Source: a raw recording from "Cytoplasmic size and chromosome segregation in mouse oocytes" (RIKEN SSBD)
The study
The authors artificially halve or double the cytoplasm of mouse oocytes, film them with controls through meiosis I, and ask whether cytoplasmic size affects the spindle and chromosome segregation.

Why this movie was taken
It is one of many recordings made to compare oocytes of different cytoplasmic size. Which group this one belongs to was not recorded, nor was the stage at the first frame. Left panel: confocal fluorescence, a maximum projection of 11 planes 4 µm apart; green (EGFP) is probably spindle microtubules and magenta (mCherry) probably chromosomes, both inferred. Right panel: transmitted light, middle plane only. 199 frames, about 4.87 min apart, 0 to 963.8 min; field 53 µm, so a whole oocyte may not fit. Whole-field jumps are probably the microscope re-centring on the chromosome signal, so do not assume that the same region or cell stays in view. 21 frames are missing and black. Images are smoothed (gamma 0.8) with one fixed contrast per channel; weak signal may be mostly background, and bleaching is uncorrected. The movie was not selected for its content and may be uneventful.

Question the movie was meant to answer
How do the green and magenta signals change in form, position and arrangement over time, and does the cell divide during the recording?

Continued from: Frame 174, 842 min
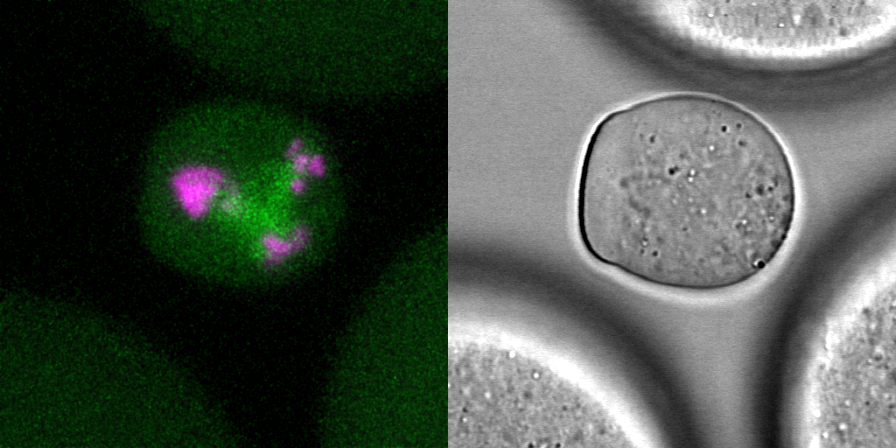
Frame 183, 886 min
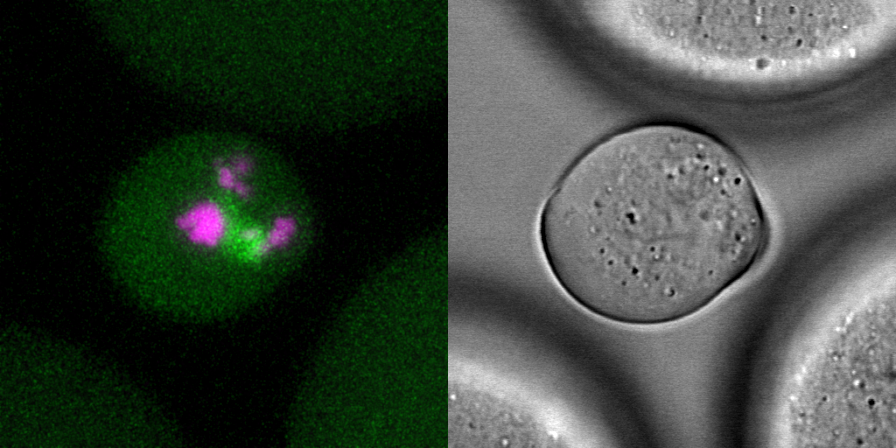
The polar body is losing its microtubule array while its chromosomes stay in three condensed groups and the cell keeps rolling, now probably in depth as well as sideways. From 842 to 886 min the microtubule signal falls by about a third and the Y-shaped array shrinks to a short, compact patch, without dimming in neighbouring cells. Two of the groups turn by roughly 45–65° overall, with some swinging back and forth, and the flattened cortex turns the same way until 876 min.

From 857 min the compact mass leaves its place near the cap and overlies the cell's centre by 886 min, as the flattened profile largely disappears. This fits the cap and its chromosomes rolling out of profile. However, part of the flat side persists at 876 min with the mass about 8 µm away, so the shortening microtubule array probably also pulled it inward. Either could explain why the groups now lie only about 6–8 µm apart in projection.

This narrowing, with no furrow, further weakens multipolar anaphase. At 886 min a second bulge appears about 4 µm from a smaller chromosome group. This revises my note that other groups lacked one: chromatin may remodel cortex there too, although a rolled-in fold or neighbour contact remains possible.

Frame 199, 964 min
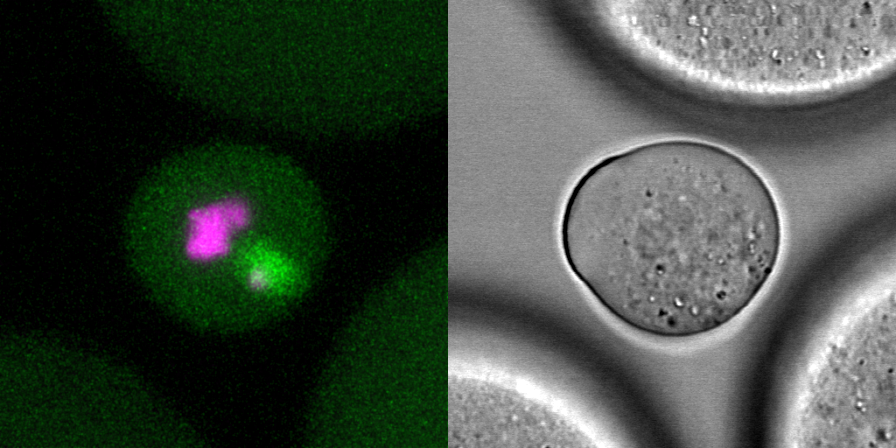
The polar body nearly loses its microtubule array, then regrows a small one beside clumped chromosomes, and ends the recording without a second division. The array thins to a short rod at 896–901 min, and at 905 min its signal is only about a fifth of its 716 min level, with neighbouring cells no dimmer. From 910 min two separate microtubule foci grow, one around a single small chromatin body and one beside another small group. They meet by 925 min and form one ball, 7–8 µm long, by 935 min, with about 40% of the earlier signal. Meanwhile the chromosome groups draw together, and by 939 min most form one lobed, very bright mass about 9 µm long.

This looks like collapse of the multipolar array, with chromatin or MTOCs nucleating new microtubules while most chromosomes lose attachment. Failing M-phase activity or early degeneration could also dissolve microtubules and clump chromatin; no fragmentation is visible and no nuclei form. Multipolar anaphase now looks unlikely.

The cortical bulge beside a small chromosome group grows prominent at 896–915 min, and by 935 min a smooth cap lies opposite the microtubules. The mass–microtubule axis hardly turns meanwhile, so the cap moved over the cell or the cell tumbled in depth. From 939 to 964 min axis and cap turn roughly 70–85° together, so the cell rolls as a unit. The cap overlies granule-poor cytoplasm on the chromosome side, consistent with chromatin-induced cortical polarity, though the mass lies about 8 µm away.

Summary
The oocyte begins in prophase I arrest with an intact nucleus. The envelope breaks down between 10 and 15 min, presumably as CDK1 activity rises. Microtubules, probably nucleated by chromatin and acentriolar MTOCs, form a ball with bivalents mostly around it by about 75–80 min. By 190 min it is a bipolar barrel with stretched bivalents, which gather into a ragged equatorial band by 243 min. The spindle then probably turns end-on (365 min), and its centre comes from about 18 to 11 µm from the nearest visible cortex between 107 and 389 min, as expected for migration.

Homologues visibly separate between 423 and 428 min. A polar body about 28 µm wide is pinching off by 487 min, and the microtubule bridge is gone by 526 min. The oocyte rebuilds a spindle by 540 min, with a chromosome band by 570 and a tight plate at 584 min, without forming a nucleus, so it enters meiosis II directly.

The field then follows the polar body. It keeps condensed chromosomes on an unstable array, which becomes three-armed by 818 min, weakens, and almost vanishes at 905 min. Two new microtubule foci then fuse into a ball beside one clumped chromosome mass (935–964 min). A neighbouring oocyte divides and rebuilds a spindle at 643–706 min.

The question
The movie answers the question mostly, though not for one cell throughout. The oocyte divides once: two chromosome groups appear at 428 min, and a polar body joined by midzone microtubules is visible at 448–487 min. Chromatin goes from nuclear shell (0 min) to condensed bivalents, plate, separated sets and a meiosis II plate (584 min). Microtubules go from diffuse with two foci to ball, barrel, midzone and a second spindle. The polar body does not visibly divide again by 964 min.

A lasting metaphase II arrest is untested because the oocyte leaves the field. The oocyte's curvature suggests a diameter near 60 µm, small beside the 70–80 µm reported for mouse oocytes (PMC4728387) and compatible with halved cytoplasm, but its group is not recorded. Segregation accuracy and the effect of cytoplasmic size cannot be judged: separated sets merge, and one cell gives no comparison.

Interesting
1. The polar body keeps condensed chromosomes for over seven hours without a stable two-pole spindle, while its sister oocyte forms one within about an hour. It may have inherited too few MTOCs or too little spindle-assembly factor. In other recordings of this dataset, a polar body of similar size also keeps scattered chromosomes, whereas a division product about 40 µm wide builds a barrel, so small volume may matter. The failure is fairly certain; the cause is a guess. Staining pericentrin and transferring oocyte cytoplasm or MTOCs would test it.

2. The polar body's microtubule signal falls to about a fifth of its 716 min level by 905 min, then partly recovers as two foci that fuse apart from the clumped chromosomes. Neighbours do not dim, so the loss is probably real depolymerisation. Failing kinetochore attachment, falling M-phase activity or early degeneration could explain it. A CDK1 activity sensor, kinetochore staining, a Ran-GTP sensor and viability dyes would help.

3. A smooth cap or flattened cortex often accompanies a chromosome group (818–842 and 886–915 min) and turns with the chromosome axis at 939–964 min. Chromatin may polarise the polar-body cortex, as chromosomes induce an actomyosin cap in mouse eggs (PMC3179692). I am moderately confident of the association but not of causation, because the whole cell rolls and the cap shifts against the chromosome–microtubule axis between 915 and 935 min. Actin imaging and dominant-negative Ran would test it.

